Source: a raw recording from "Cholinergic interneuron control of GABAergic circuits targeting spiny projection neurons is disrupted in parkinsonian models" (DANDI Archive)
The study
The authors ask how striatal cholinergic interneurons, which release acetylcholine, control GABAergic interneurons that regulate spiny projection neurons, comparing healthy mice with mouse models of Parkinson's disease.

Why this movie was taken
It is one of many repeated trials, in control and model mice, made to measure electrically evoked acetylcholine release; it was not chosen for what it shows. This is a Parkinson's model mouse (C57BL/6 male; keywords mention dopamine depletion), mouse 1, slice 4, field 2, trial 1. A live 280 µm sagittal striatal slice was imaged by two-photon microscopy (920 nm). GRAB-ACh3.0 is a membrane sensor that brightens when it binds extracellular acetylcholine. Left: fluorescence, fixed contrast. Right: dF/F against the 3 s before the pulse, black -20%, white +150%, same scale across the study's clips. The scanned disc is 50 µm across (0.13 µm raw pixels, enlarged 3x); black corners and central dot are unscanned. 228 frames cover 0 to 11.66 s, about 51 ms apart. One electrical pulse is logged at 4.95 s, from a bipolar electrode outside the field. Frames are smoothed in space and over 3 frames, which blurs onset timing; flicker is photon noise. Motion and bleaching are uncorrected. Any drug present is not stated in the caption.

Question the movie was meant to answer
Does the acetylcholine sensor signal change around a single electrical pulse in this field, and if so, when, where, by how much and for how long?

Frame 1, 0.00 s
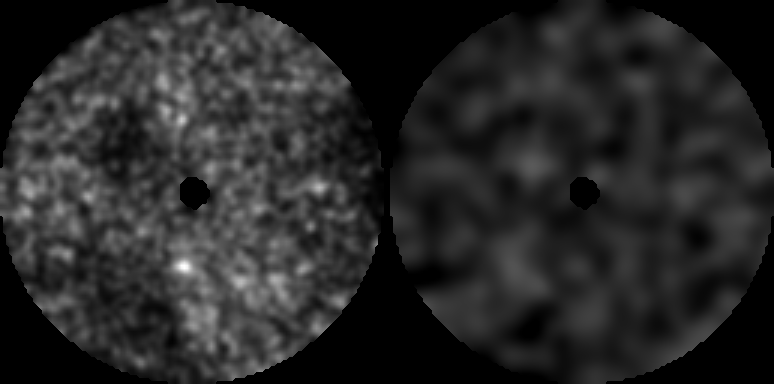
This patch of striatal neuropil is at rest, about five seconds before the pulse. Cholinergic interneurons are only a percent or two of striatal neurons, but their dense axons supply most of the local acetylcholine. In slices they fire on their own, slowly and irregularly at about 3–10 Hz (PMC8878708), so a low acetylcholine tone is expected, set by the balance of release, diffusion and breakdown by acetylcholinesterase. One model argues that striatal acetylcholinesterase is too sparse to shape the first milliseconds close to a release site, where diffusion dominates (PMC8878708). GRAB-ACh3.0, an M3 muscarinic receptor fused to a circularly permuted GFP, reports the acetylcholine that reaches and binds it.

The sensor membrane forms a fine, uneven mesh, as expected of packed dendrites, axons and perhaps glial processes. Darker patches several micrometres across are probably unlabelled somata or fibre bundles, and the brightest spot may be sensor-rich membrane or autofluorescence; neither identifies a release site. The dF/F map averages about 4% above the baseline used later, with patchy variation that photon noise can explain, so no release event stands out. Because dF/F is relative to this baseline, it cannot reveal the absolute tone.

The pulse should depolarise cholinergic axons directly, and possibly other inputs that excite them. Dopamine normally restrains these interneurons through D2 receptors; in this Parkinson's model that brake is probably weakened, though one trial cannot test this. The trial asks how much acetylcholine is released, where, and how quickly it clears.

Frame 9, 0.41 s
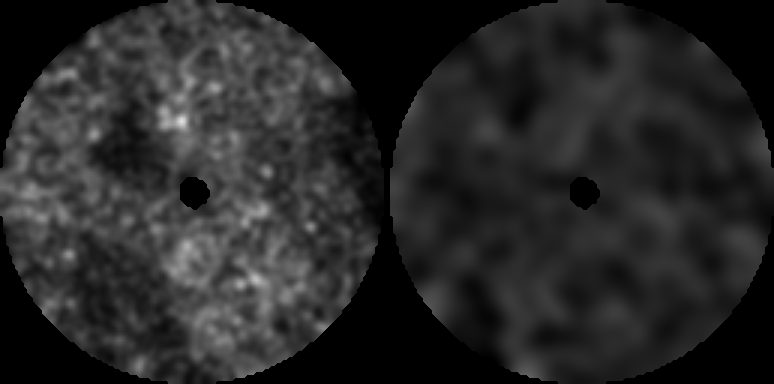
The acetylcholine level stays at its resting balance, with no detectable release event in these first 0.4 s. The dF/F map stays level at about 4% above the later baseline, and its faint patches appear and vanish in different places from frame to frame instead of growing or spreading from a source. Spontaneous firing of cholinergic axons may continue below this noise level, or may add only a steady tone.

The dark patches and a small bright cluster beside the upper one keep their places, so they probably reflect real tissue structure. The brightest spot below the centre dims by about a quarter by 0.26 s but does not disappear: its site stays about twice as bright as the typical tissue around it. It is therefore probably a lasting bright structure, sensor-rich membrane or autofluorescence, with photon noise added at the start. The brief extra brightness is no evidence of local acetylcholine release, because nothing of similar size rises around it.

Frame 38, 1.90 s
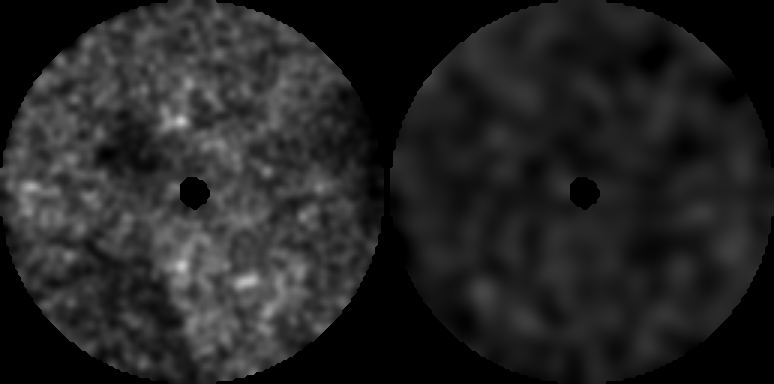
The striatal patch stays at its resting acetylcholine balance, with no release event visible up to 1.90 s. The patches in the dF/F map change place from one sampled frame to the next, and none persists. A synchronous burst of cholinergic axons would probably have lifted much of the field together, but the field's average never jumps upward; scattered single-axon release could still be hidden in the noise.

These frames come before the 3 s baseline window, which starts at about 1.95 s, so their level is informative. The average drifts down slowly, from about 4% above baseline at the start to about 1% by 1.9 s. Slow bleaching at the start of scanning is the likeliest reason, since other fields from this study, control mice included, also begin 4–9% high; a real fall in acetylcholine tone cannot be excluded from this field alone.

The dark areas hold their positions and outlines. The upper one, roughly 8–10 µm across, would fit an unlabelled spiny projection neuron soma, though that is a guess from size. The bright cluster beside it flickers in place, suggesting stable membrane or autofluorescence.

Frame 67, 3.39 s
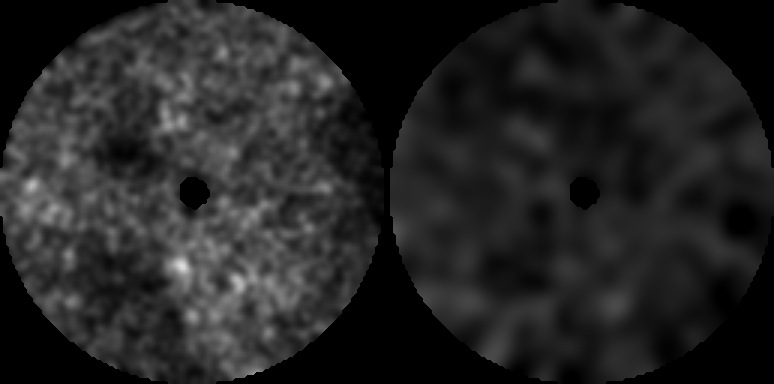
The striatal patch still holds its resting acetylcholine balance through 3.39 s, with no sign of a spontaneous synchronous release. These frames fall inside the 3 s baseline, so their average is near zero by construction; the useful evidence is that no part of the field rises and then decays within the window.

Faint dF/F patches recur in the dim lower-left tissue, but in different spots each time, without a shared onset or spread. That region probably has little sensor membrane, so dividing by its low baseline exaggerates photon noise; repeated release from one cholinergic varicosity should instead return to the same place. Weak, asynchronous firing could still go undetected.

The presumed soma and the dim lower-left area keep their positions, so the tissue is not visibly drifting sideways. This leaves a steady reference for the pulse, still about 1.6 s away.

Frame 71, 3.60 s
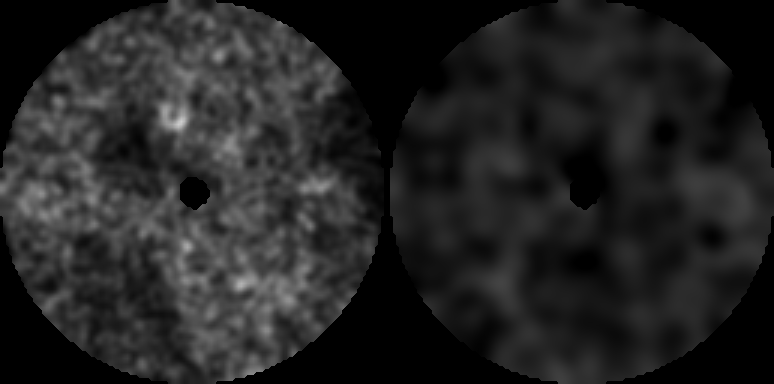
The striatal patch stays at its resting acetylcholine balance from 3.39 to 3.60 s, with no release event. The clearest change is a negative dF/F patch in the dim lower-left tissue at 3.44–3.49 s, gone by 3.54 s. A pause in cholinergic firing could lower tone, but it would probably affect a wider area, and the field as a whole does not fall with it. Photon noise over a low baseline, prolonged by the three-frame smoothing, is more likely.

The bright spot just below the centre dims again between 3.39 and 3.60 s, while dF/F there is only slightly raised beforehand. This is the place that was brightest at the start, and it stays bright on average, so it is a lasting structure, sensor-rich membrane or autofluorescence, that flickers with photon noise. The cluster beside the presumed soma brightens somewhat by 3.60 s without a clear dF/F rise, which again fits flicker on a stable structure.

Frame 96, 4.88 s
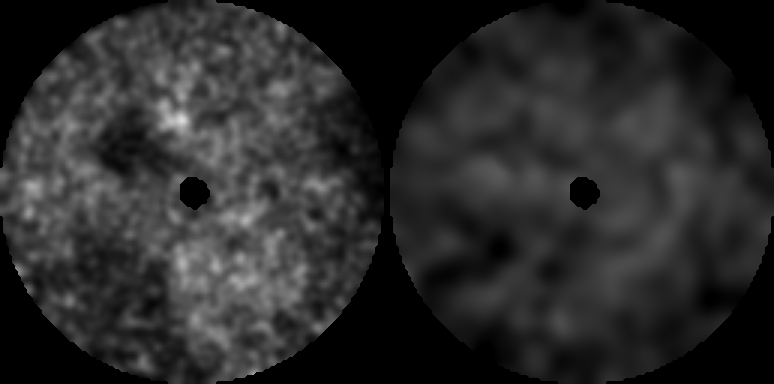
Acetylcholine stays at its resting level through 4.83 s; then, at 4.88 s, the sensor brightens across the middle of the field, by about 9% dF/F on average in the neuropil and about 16% around the centre. Unlike the earlier drifting patches, this rise covers tissue all around the centre. It is absent at the outer edge and in the dim lower-left area. The presumed soma stays dark while the surrounding mesh brightens, as expected if sensor-bearing membrane is binding transmitter.

This is probably the first sign of evoked release, although the frame is labelled 0.07 s before the pulse. The three-frame smoothing mixes in a quarter of the next frame, which spans 4.95 s, so the rise does not show that release preceded stimulation. A spontaneous synchronous burst or a stimulus artefact remains possible. A continued climb and slow decay would support release. The centre leading the edge need not mean spread: other fields from this study, controls included, show the same order, as expected if each scan reaches the edge before the centre. Brightening all around the centre suggests many cholinergic varicosities acting together, though one smoothed frame cannot settle this.

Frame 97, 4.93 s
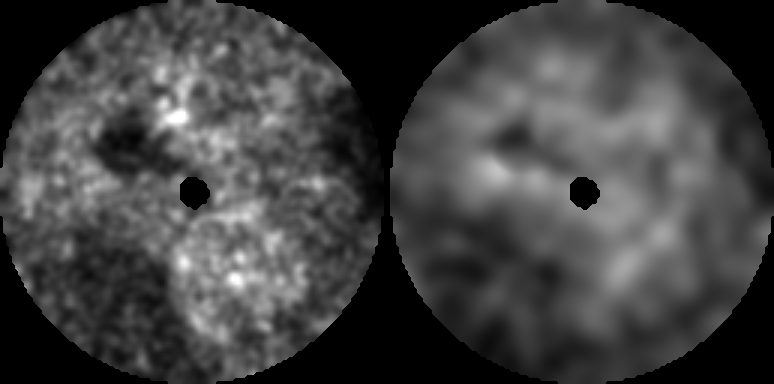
Acetylcholine is now binding the sensor across most of the neuropil, as expected when many cholinergic axons release together. Within one frame, dF/F climbs from about 9% to about 40% on average, with most neuropil between 20 and 60%, and a patch bordering the presumed soma reaches about 105%. Several patches already raised at 4.88 s are stronger now, so this is a continuing rise rather than flicker.

The dim lower-left tissue barely responds, at about 3%, and the presumed soma responds much less than its surroundings. That weakens the stimulus-artefact explanation: added light should inflate dF/F most where baseline is low, and a gain change should affect all areas alike. These areas probably contain little functional sensor, so their weak response does not prove that less acetylcholine reached them. The strongest patch may lie near active varicosities, but its low baseline, uneven sensor density or noise could also produce it.

The edge lags, at about 20% against 50–60% nearer the centre, as it does in other fields from this study, so scan order rather than outward spread probably explains it. Smoothing includes light from after the pulse, so the 4.93 s label does not place release before stimulation.

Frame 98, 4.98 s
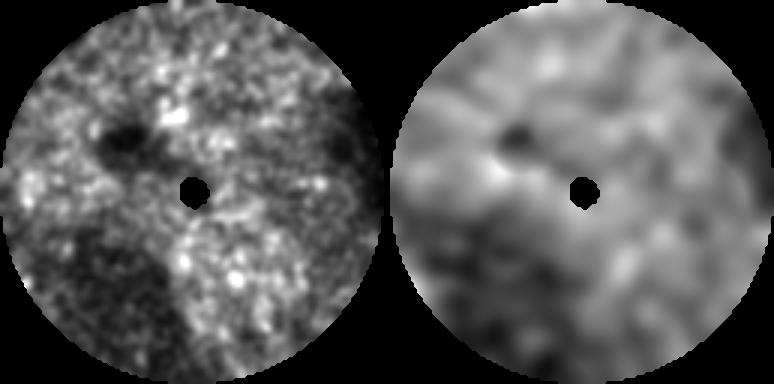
Acetylcholine binding is still rising across the neuropil just after the logged pulse, as expected if many cholinergic varicosities released together. The neuropil averages about 70% dF/F, mostly 55–85%, up from about 40%, and the patch bordering the presumed soma, already the strongest, reaches about 135–145%. Because it intensifies in place, it probably marks responsive sensor membrane, perhaps near active varicosities, rather than noise alone.

The rise came as one small step at 4.88 s and two large, similar ones at 4.93 and 4.98 s. An abrupt jump during the frame that spans the pulse would give this pattern after three-frame smoothing, so the true rise may be faster than it looks.

The margins have largely caught up. Outward diffusion is not needed to explain this, since scan order gives the same lag in other fields. The bright cluster beside the presumed soma and the bright spot below the centre brighten roughly in proportion with the neuropil, so they are mostly sensor-bearing membrane rather than autofluorescence. The presumed soma and dim lower-left tissue still respond weakly, probably because they hold little functional sensor. The dark patch at the right margin also looks weak, but the map damps such dim tissue and its signal is too noisy to judge.

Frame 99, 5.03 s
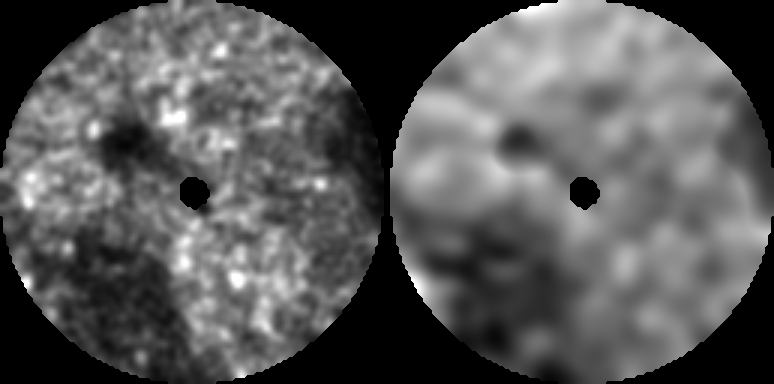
The rise in acetylcholine binding has levelled off about 0.08 s after the logged pulse. The neuropil still averages just under 70% dF/F, mostly 53–85%, with gains toward the upper margin offset by losses around and right of the centre. A flat top only two smoothed frames long can hide a narrower peak, so binding need not have been sustained. One small and two large steps followed by this turn fit a single, fast, synchronous release during the frame that spans the pulse.

Free acetylcholine is probably already falling by diffusion and acetylcholinesterase, while the slower-unbinding sensor holds the signal up. Continued release could also sustain it; the decay should help, but may not separate the two.

The strong patch bordering the presumed soma drops from about 140% to 115–120%, while most of its neighbours barely change. It sits over dim tissue where the ratio is noisy, so its extra height was probably partly noise or early decay, which weakens the earlier suggestion of nearby active varicosities. The presumed soma and dim lower-left tissue still respond weakly.

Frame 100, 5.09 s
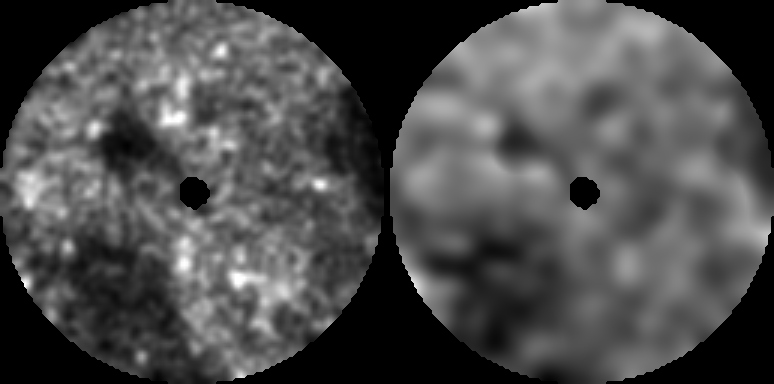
Acetylcholine binding has started to fall across the neuropil, about 0.14 s after the logged pulse: the average drops from just under 70% to about 53% dF/F, with most tissue at 40–65%. The loss is widespread, so it is more than local flicker, and it suggests that sensor unbinding now outpaces new binding. Diffusion and acetylcholinesterase have probably already removed much of the free transmitter, with little further release to replace it; release sustained at the peak rate is now less likely, though a weaker tail could remain.

Parts of the centre and the tissue to its right, which had begun to dip at 5.03 s, are now lower than parts of the upper and right margins. If each scan reaches the centre last, as the centre-first rise suggested, the centre is also sampled later in the decay, so faster local clearance is not needed to explain this.

Because dimming this fast is now general, the earlier drop in the strong patch beside the presumed soma may have been partly early decay, not only noise. The presumed soma and a smaller weak spot above and right of the centre keep their places, as expected if little functional sensor lies there.

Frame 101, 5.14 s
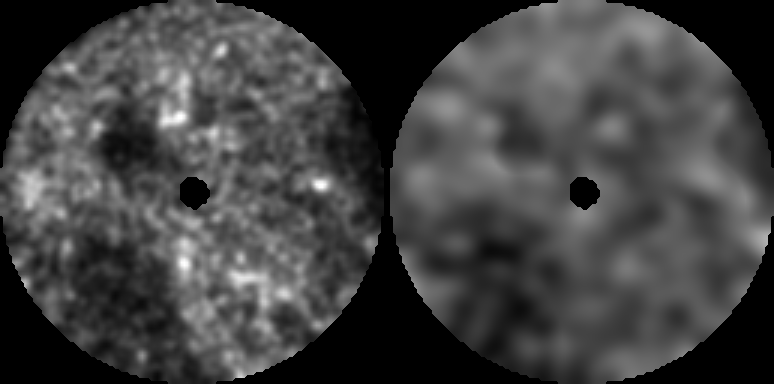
Acetylcholine binding keeps falling across the neuropil: the average drops from about 53% to 39% dF/F, with most tissue at 30–50%, so a little more than half the peak remains about 0.19 s after the logged pulse. Sensor unbinding now clearly outpaces new binding, which fits a brief release followed by rapid removal of free transmitter. In other mouse striatal slices, blocking acetylcholinesterase prolongs the GRAB-ACh3.0 signal after a single pulse (PMC13449880), so the enzyme probably contributes here along with diffusion. A weak tail of release remains possible.

The presumed soma changes less than the tissue around it, so the contrast between them shrinks, as expected if the signal is being lost from sensor-bearing membrane. The dark areas and bright clusters keep their places, making focus drift an unlikely cause.

A small patch above and right of the centre and a strip near the right margin remain relatively high; one frame cannot separate lingering acetylcholine from noise.

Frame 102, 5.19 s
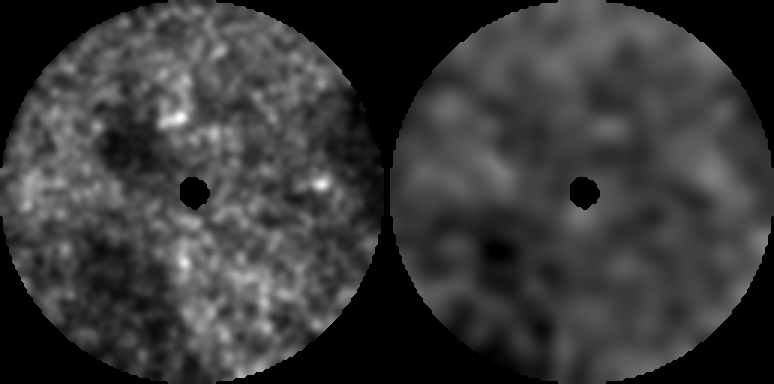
Acetylcholine binding continues to fall across the neuropil as the sensor empties. Most tissue drops from about 30–50% to 20–35% dF/F, a little over a third of its peak, about 0.24 s after the logged pulse. The recent losses remove about a third of the remaining signal per frame, with no sign yet of slowing onto a plateau. That argues against a substantial tail of release, though sensor unbinding could be setting this pace while diffusion and acetylcholinesterase clear the free transmitter faster.

The presumed soma now nearly matches its surroundings in dF/F, as expected when the sensor-bearing membrane around it returns toward rest. The small patch above and right of the centre persists but dims. Tissue at the soma's lower border, where the strongest response was, is still at about 55%, roughly twice the average. Neighbouring frames share smoothed data and this border has a low baseline, so its persistence is weak evidence for lingering acetylcholine.

Part of the dim lower-left tissue reads near or below baseline. Cholinergic interneurons can pause after synchronous activation, but such a local dip over weak sensor signal is more likely noise.

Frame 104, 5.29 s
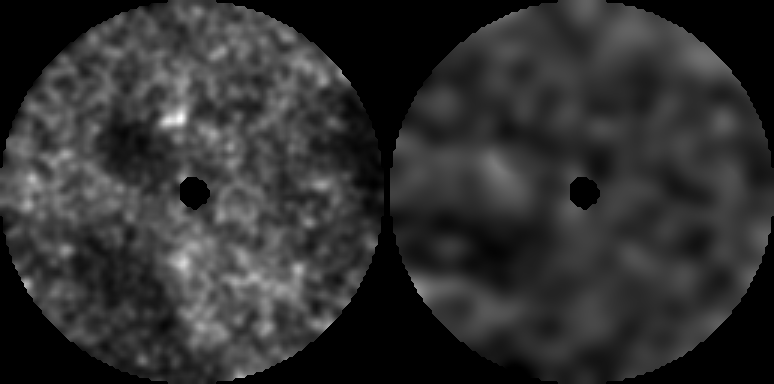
Acetylcholine binding is approaching its resting level across the neuropil as the sensor keeps emptying. Most tissue falls from about 20–35% to roughly 7–20% dF/F, about a fifth of its peak 0.34 s after the logged pulse. The steps are getting smaller, as expected of a roughly exponential decay. A small residue remains, but it could be the end of sensor unbinding as easily as a weak tail of release.

The small patch above and right of the centre and the strip near the right margin fade nearly into their surroundings, which weakens the case for acetylcholine lingering there. The spot at the presumed soma's lower border stays much higher, at about 55–60%, and has barely fallen since 5.19 s. Slow local clearance is possible in this place, which also gave the strongest response, but its low baseline inflates both signal and noise.

The dim lower-left tissue now holds both a broader near-zero dip and a raised band. Such opposite changes side by side fit noise better than a pause in cholinergic firing.

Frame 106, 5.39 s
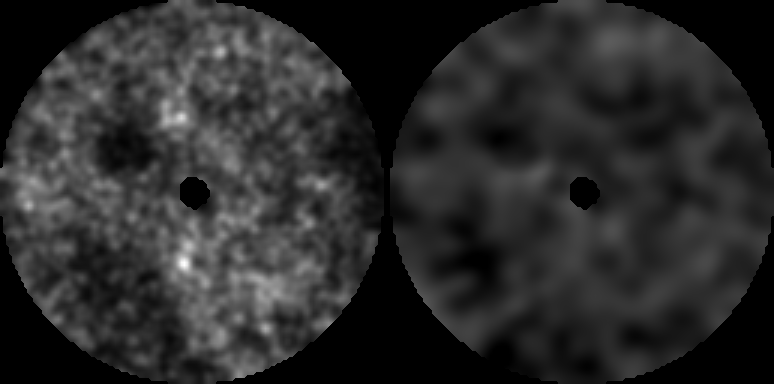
Acetylcholine binding is settling close to rest: most of the neuropil slips from about 10–20% to roughly 5–15% dF/F by 0.44 s after the logged pulse. The fall is now slow, as expected for the end of a roughly exponential decay, with no second rise to suggest renewed release. A small residue is hard to separate from noise, so either the last sensor unbinding or slightly raised tone could account for it.

The high spot at the presumed soma's lower border largely fades by 5.34 s, which weakens the case for slow clearance there. The raised band in the dim lower-left tissue is also mostly gone by 5.39 s, while near- or below-baseline dips appear there and within the presumed soma. These low-sensor areas amplify noise, so the dips are not good evidence of a cholinergic pause. Tissue near the upper margin stays slightly higher, perhaps a lingering remnant of the response.

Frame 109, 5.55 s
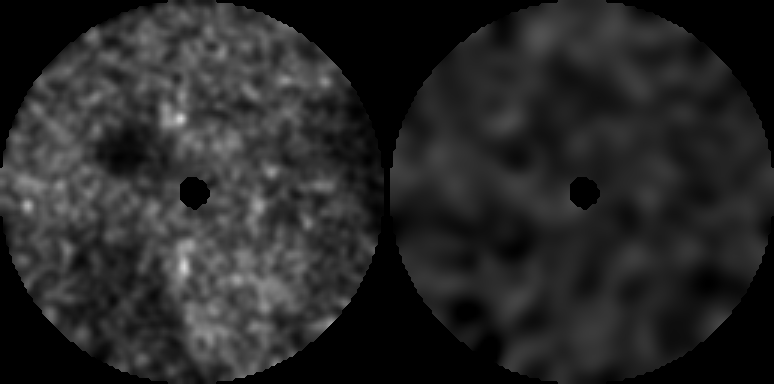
Acetylcholine binding has nearly returned to rest: most of the neuropil drifts from about 5–15% to roughly 0–10% dF/F by 0.60 s after the logged pulse. The change is now no larger than local flicker, and no second field-wide rise appears, so most of the sensor has probably released its transmitter. A residue of a few percent could still hide in the noise.

The raised spot at the presumed soma's lower border had not gone for good: it returns as a crescent at 5.44 s, beside a dip within the soma, and fades by 5.55 s. Paired opposite changes along this edge could come from a slight tissue shift or noise over low baseline, rather than renewed release there.

The dip in the dim lower-left tissue is broadest at 5.44 s, then breaks up and changes place. A cholinergic pause should lower tone across the neuropil, and most of it does not fall below baseline, so no pause is resolved here.

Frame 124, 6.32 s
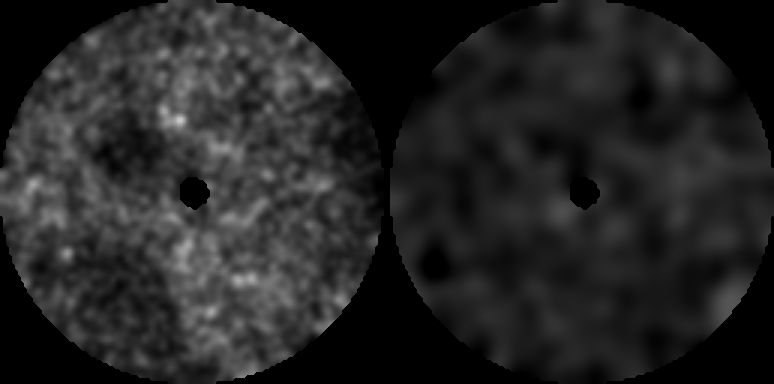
Acetylcholine binding is back at about its resting level and stays there from 0.60 to 1.37 s after the logged pulse. Most of the neuropil hovers around zero dF/F, and the slightly raised tissue near the upper margin no longer stands out by 6.32 s, so any lingering remnant there has gone or is lost in noise. With no second field-wide rise, the cholinergic axons show no delayed or rebound synchronous release.

The tissue does not settle clearly below baseline either. A post-activation pause in cholinergic firing would probably lower tone broadly, whereas the deepest dip, in the dim lower-left tissue at 6.06 s, has changed shape and place by 6.16 s. A small pause could go undetected if resting tone binds little sensor. Brief raised spots at the margins and beside the centre do not recur in a fixed place, so they are not evidence of local release.

The presumed soma and bright clusters keep their places, supporting true recovery over focus loss.

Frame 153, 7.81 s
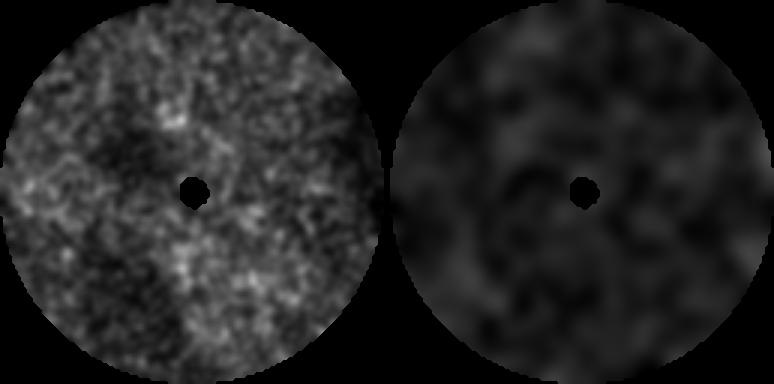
The striatal patch stays near its resting acetylcholine balance from 1.37 to 2.86 s after the logged pulse. The cholinergic axons show no late release wave on the scale of the evoked one, and the neuropil average never rises above its pre-pulse level. Brief or weak single-axon events could be missed.

That average has slipped to about 2% below baseline. A cholinergic pause could lower it, but the change is slow, continues the decline present since the start of the trial and appears in the other fields too, controls included, so slow bleaching is the likelier cause. No deeper, sharper fall reveals a pause.

The raised spot at the lower right margin at 6.32 s is gone by 6.57 s, and later spots appear at other margins, where photon noise is a better explanation than a persistent release site. Dips also change place.

The presumed soma and the bright cluster beside it hold their positions. With baseline fluorescence largely preserved and little bleaching, the earlier decay looks like true sensor recovery rather than focus loss.

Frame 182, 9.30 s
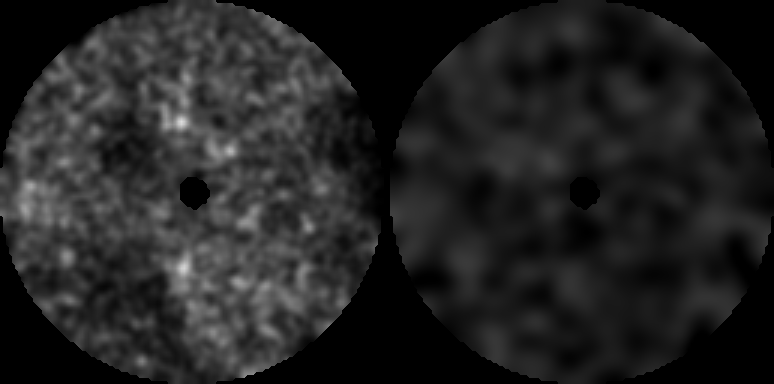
The striatal patch stays near its resting acetylcholine balance from 2.86 to 4.35 s after the logged pulse. The neuropil average holds steady at about 2% below baseline, with no field-wide rise and no sudden fall. The cholinergic axons therefore show neither a late synchronous burst nor a resolvable pause, and the evoked response remains a single event lasting a few hundred milliseconds.

A faintly raised patch above and right of the centre appears in about the same place at 9.04 and 9.30 s, but it falls to or below baseline at about 9.2 s in between. At its strongest, about 25%, it only equals the highest flicker in a typical frame before the pulse, so it is probably coincidence rather than weak local release. Dips in the dim lower-left tissue at 8.06 and 8.53 s are absent at 8.32 s, as expected of noise over little sensor.

The presumed soma and its neighbouring bright cluster persist, so lost focus is unlikely to be hiding a response.

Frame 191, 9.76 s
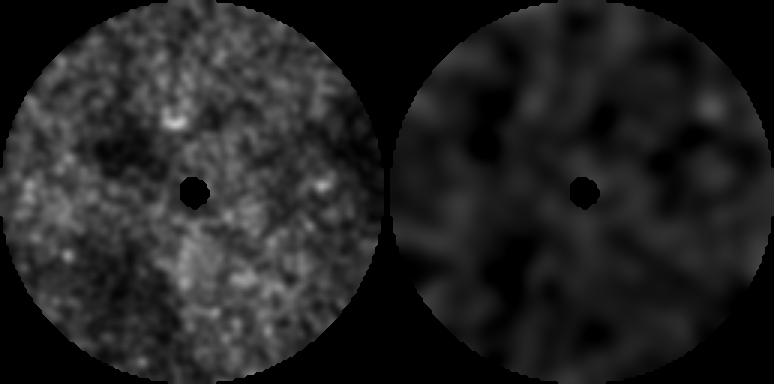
The striatal patch stays at its resting acetylcholine balance from 4.35 to 4.81 s after the logged pulse, with no field-wide rise or sustained fall. The faint patch above and right of the centre is no longer distinct by 9.45 s, and a small dip lies near there by 9.76 s, which weakens the suggestion of weak local release.

A raised spot in the dim lower-left tissue lasts from about 9.55 to 9.66 s, and a broader, fainter one beside the centre peaks at 9.66 s; both are gone by 9.76 s. The evoked signal itself halved in about 0.1 s, so brevity alone does not rule out small release events. Still, three-frame smoothing can stretch noise this long, and the lower-left spot sits over little sensor. The presumed soma dips at 9.55 s, recovers by 9.61 s and dips again at 9.76 s, again more like noise than a cholinergic pause.

